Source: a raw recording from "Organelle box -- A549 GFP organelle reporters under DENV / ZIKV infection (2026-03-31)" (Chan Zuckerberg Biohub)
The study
Live A549 human lung adenocarcinoma cells, each well carrying one GFP-tagged organelle marker, were imaged in 3D every 6 h on a spinning-disk confocal in two uninfected wells, one Dengue-virus well and one Zika-virus well. For this marker there are 17 uninfected fields (wells A2, B2), 9 Dengue (C2) and 9 Zika (D2).

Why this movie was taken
It is one uninfected control field, well B2, for comparison with the infected wells. It was not chosen for what it shows and may be uneventful. Left panel: GFP-tagged TOMM20, marking the mitochondrial outer membrane, as a maximum projection that may not span the whole cell depth; reduced in size, gamma 0.7, fixed contrast, brightest parts can saturate. Right panel: label-free phase of the same field, one plane. 0.352 µm per pixel. Only 4 frames, at 0, 6, 12 and 18 h after the first; filming began a few hours after virus was added to the infected wells. Cells can move, divide or detach unseen between frames. Bleaching, drift and focus are uncorrected. Fields of one well may overlap and are not independent replicates.

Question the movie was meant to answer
Without virus, what do the mitochondria and the cells look like over 18 h, and what, if anything, changes?

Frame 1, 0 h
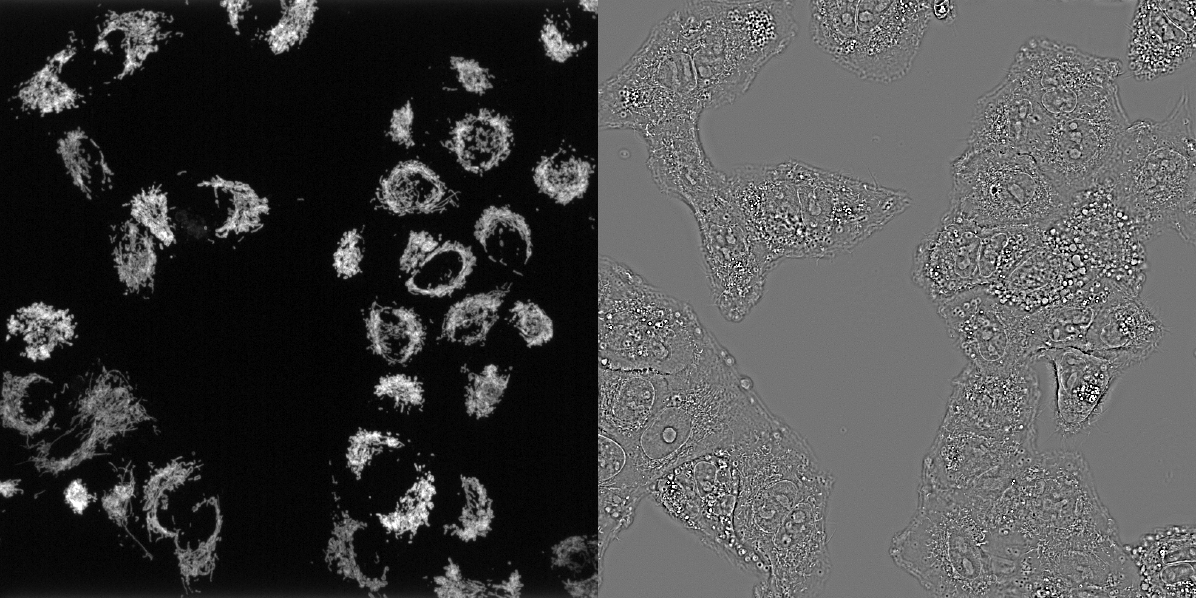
These A549 cells, a lung adenocarcinoma line, are growing as flat epithelial islands with free space between them, and their mitochondria are gathered mainly around the nuclei. TOMM20 is a receptor of the outer-membrane import complex, so its GFP tag outlines mitochondrial shape and position but does not report membrane potential or ATP output. In cells generally, motors carry mitochondria along microtubules, while fusion by mitofusins and OPA1 and fission by DRP1 set their length. Dengue and Zika viruses have been reported to disturb this balance (PMC4696832, PMC10539660), so this virus-free well shows how much the network varies and changes on its own.

At this first time point, many cells hold their mitochondria in rings or crescents around a dark nucleus, leaving the thin outer cytoplasm, visible in phase, nearly empty. Network form already differs between neighbours: one spread cell in the lower-left island has long, thin, dimmer tubules, whereas others have short, densely packed, brighter elements. Brightness may reflect tag expression or cell thickness as much as mitochondrial mass. Phase shows intact nuclei with nucleoli and no obvious mitotic cells. Several cells carry refractile granules, most strikingly in the right-hand island, where bright beads up to about 3 µm wide lie mostly outside the mitochondrial rings and, in places, along free cell borders. They could be lipid droplets, vesicles or surface blebs; no marker here tells these apart. The population looks attached and viable, but heterogeneous even without virus.

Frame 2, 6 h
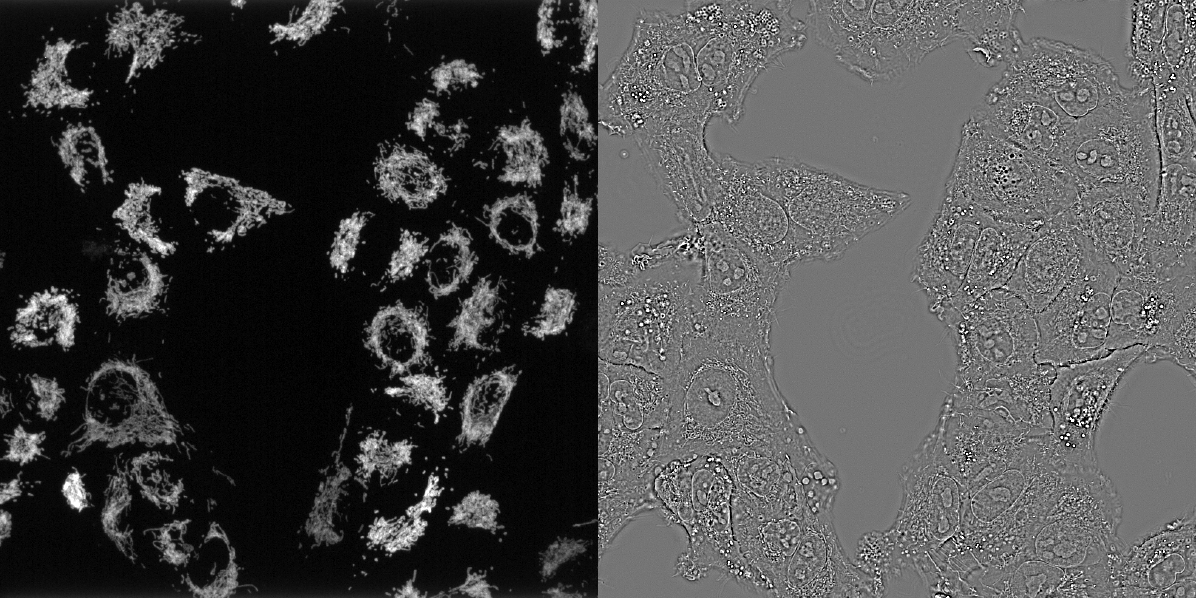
The uninfected cells stay spread and attached while rearranging their islands, and the bare area falls from roughly 39% to 28% of the field. The upper-left group now meets the island below it across a strip that was bare at 0 h, and the left and right islands also touch above and below the central gap, so a corridor that ran through the field has become an enclosed opening. Lamellipodial crawling and spreading probably closed these contacts, though six hours between frames hides the route. No cell is caught rounded in mitosis, so unseen divisions remain possible.

Mitochondria stay mostly perinuclear but are redistributed within cells. In the pointed cell facing the gap, the former crescent now extends along the taper toward the tip, probably carried there on microtubules. The tip itself has not advanced, so the mitochondria moved within the cell rather than with its front. Several cells in the right-hand island show looser networks with more distinct threads at their margins; fusion, elongation or simply flatter cells could explain this. Rings and compact clusters persist, with no general fragmentation or collapse.

The bright beads that covered part of that island are nearly gone, and those on the border of the lower-right corner cell have also thinned, while the nuclei beneath stay in view. Surface blebs may have retracted, or droplets or vesicles may have been consumed or released; a different phase plane could contribute.

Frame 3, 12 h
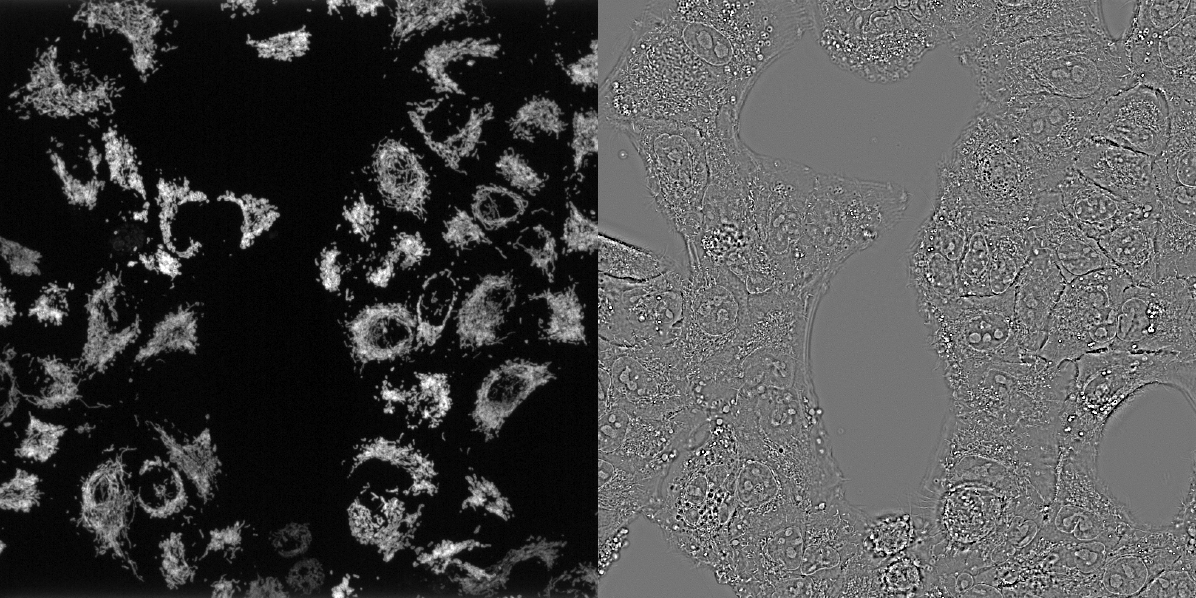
The uninfected islands keep closing on free space, with bare area down to about 21%: the left-hand island's edge advances into the lower part of the central gap, the right-hand margin comes within about 7 µm of the stationary pointed tip, and the lower-right opening shrinks.

Division is now likely. The large, dim cell with long tubules is no longer recognizable; where it lay, two cells of similarly modest TOMM20 brightness have adjacent nuclei and mitochondria on opposite outer sides, as daughters can after mitochondria are carried outward in late cytokinesis (PMC4538849). Near the gap's lower end, two small, rounded, granular cells with very dim TOMM20 sit together where a dim, elongated cell lay at 6 h, so they may be its daughters, though dying cells are not excluded. Beside them a larger cell, about 20 µm across, has rounded up with thin retraction fibres, its mitochondria packed into a dense disc; it could be in mitosis or only loosely attached. No spindle or chromosomes are visible. Rounded cells look dimmer partly because mitochondria spread through greater depth.

The pointed cell's mitochondria have withdrawn from around the nucleus and gather on its tip side, while its neighbour keeps a C-shaped cluster. Both show thicker, probably shorter elements than at 6 h, suggesting local fission or swelling, though focus may contribute; the field as a whole shows no such shift. Granule-rich cells persist, including one in the lower-left island whose droplets are now darker and more distinct.

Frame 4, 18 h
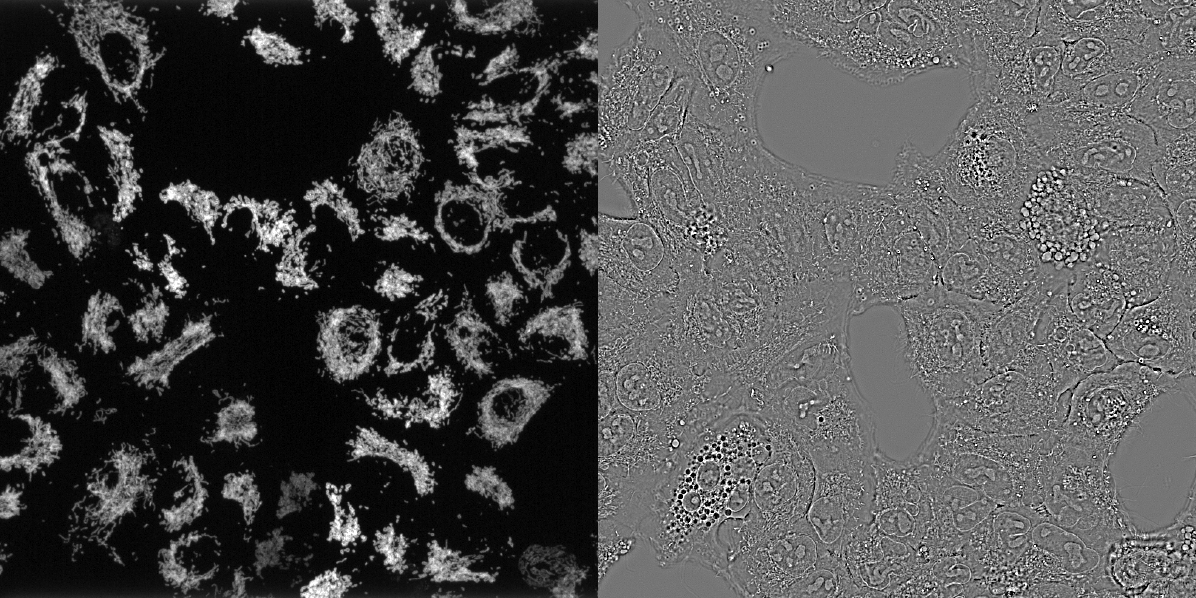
The uninfected islands are joining into a nearly continuous sheet, with only about 11% of the field still bare: cells now span the middle of the central gap, splitting it into two smaller openings. The strait at the pointed front was already only about 7 µm wide at 12 h, and either side could have crossed it. Bridging cells carry bright, short, thick mitochondria in crescents beside their nuclei, so that form persists there, while threads and rings remain elsewhere. Near the lower opening, a formerly fan-shaped network now runs in parallel strands, probably aligned with microtubules as its cell elongated.

Two very dim TOMM20 cells still lie near the small rounded pair seen at 12 h but are now flatter, with clear nuclei and nearly twice the signal per area. If they are the same cells, this favours post-mitotic respreading over death: part of their dimness came from rounding, and the rest probably from low tag expression. The large rounded cell is gone, and two flat cells with bright mitochondrial clusters lie in its place, so it may have divided or simply respread. In the lower-right corner another dim cell has rounded, its mitochondria spread as a fine, even mesh, possibly entering mitosis.

Two cells now hold strikingly large refractile droplets, vacuoles or beads. The lower-left one was already granular at 12 h, suggesting growth or fusion of its dark droplets, and retains a threaded network. The right-hand one is ringed by bright beads where none stood out at 6 or 12 h; they resemble those this island carried at 0 h, so they may be blebs or vesicles that come and go. There is still no population-wide mitochondrial fragmentation or collapse without virus.

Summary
Uninfected A549 cells spread, crawl and probably divide to fill free space, while motors, microtubules, fusion and fission shape each cell's mitochondria. TOMM20 reports the resulting outer-membrane distribution, not respiration. At 0 h the cells formed separate islands, most with mitochondria packed in rings, crescents or clusters around nuclei. By 6 h the left-hand groups had joined and contacts above and below had enclosed the central gap, while the pointed cell's mitochondria extended along its taper. At 12 h islands were more crowded, the gap-facing cells held thicker, probably shorter mitochondria than at 6 h, and a small, rounded, dim TOMM20 pair and a larger rounded cell had appeared. By 18 h cells bridged the central gap, leaving a near-continuous sheet with openings; bare area had fallen from about 39% to 11%. Short, thick mitochondria filled crescents in the bridge, while rings and threads persisted elsewhere. Separate mitochondrial clusters rose from about 36 to 51, consistent with division plus cells entering the field; rounded cells suggest division, but no chromosomes or spindle confirm it. Two cells ended with large droplets, vacuoles or beads.

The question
This movie answers the question partly. Without virus, the cells stayed attached and became more confluent, as all four frames show; other uninfected fields, and infected ones, also fill in. Mitochondria remained mainly perinuclear, with rings, crescents, clusters and threads coexisting at 0 and 18 h. No population-wide fragmentation, collapse or loss of TOMM20 signal appeared, and average mitochondrial texture in the field hardly changed. Individual networks did change, most clearly near the gap at 6–18 h, and rounding temporarily made cells look dim, so local short mitochondria, dim rounded cells, bright beads or vacuolation alone would not indicate infection. Six-hour gaps prevent reliable tracking, and projection, focus and cell thickness limit judgments of length. One field cannot define the normal range or separate time from rising density; the remaining uninfected fields and density-matched infected fields are needed.

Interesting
1. The gap-facing and bridging cells held short, thick, bright mitochondria (12–18 h). In A549 cells, raising HMGB1 increases DRP1-linked fission and mitochondrial transport to the leading edge (PMC8036886), so migration or spreading may favour this form. Against a simple link, the pointed tip barely moved from 0 to 12 h, and its cells' mitochondria were about as thick at 0 h as at 12 h. Confidence is low, because few cells are involved and identities are uncertain. Imaging every few minutes, with DRP1 or Miro1 depletion, would test this.

2. Two cells held large round bodies at 18 h with opposite phase contrast: mostly dark in the lower-left cell, bright in the right-hand one. The dark droplets seem to have grown in a cell already granular earlier. The bright beads instead resemble those that covered the same island at 0 h and were nearly absent at 6–12 h; similar beads line cell borders in other uninfected fields. Watery vacuoles and transient surface blebs are possible, as are lipid droplets or similar bodies at different heights. Phase z-stacks with neutral-lipid, LAMP1 and plasma-membrane labels would decide. The lower-left cell's persisting threads suggest vacuolation need not fragment mitochondria.

3. Two dim TOMM20 cells lay together while small and rounded at 12 h, near where one dim, elongated cell lay at 6 h, and a similarly dim pair was flatter and brighter at 18 h. They may be sisters inheriting low tag expression; confidence is moderate. A larger rounded cell beside them was replaced by two bright, flat cells, a second possible division with lower confidence. Lineage tracking with a DNA dye, then endogenous TOMM20 staining, would separate low tagging from low mitochondrial mass.

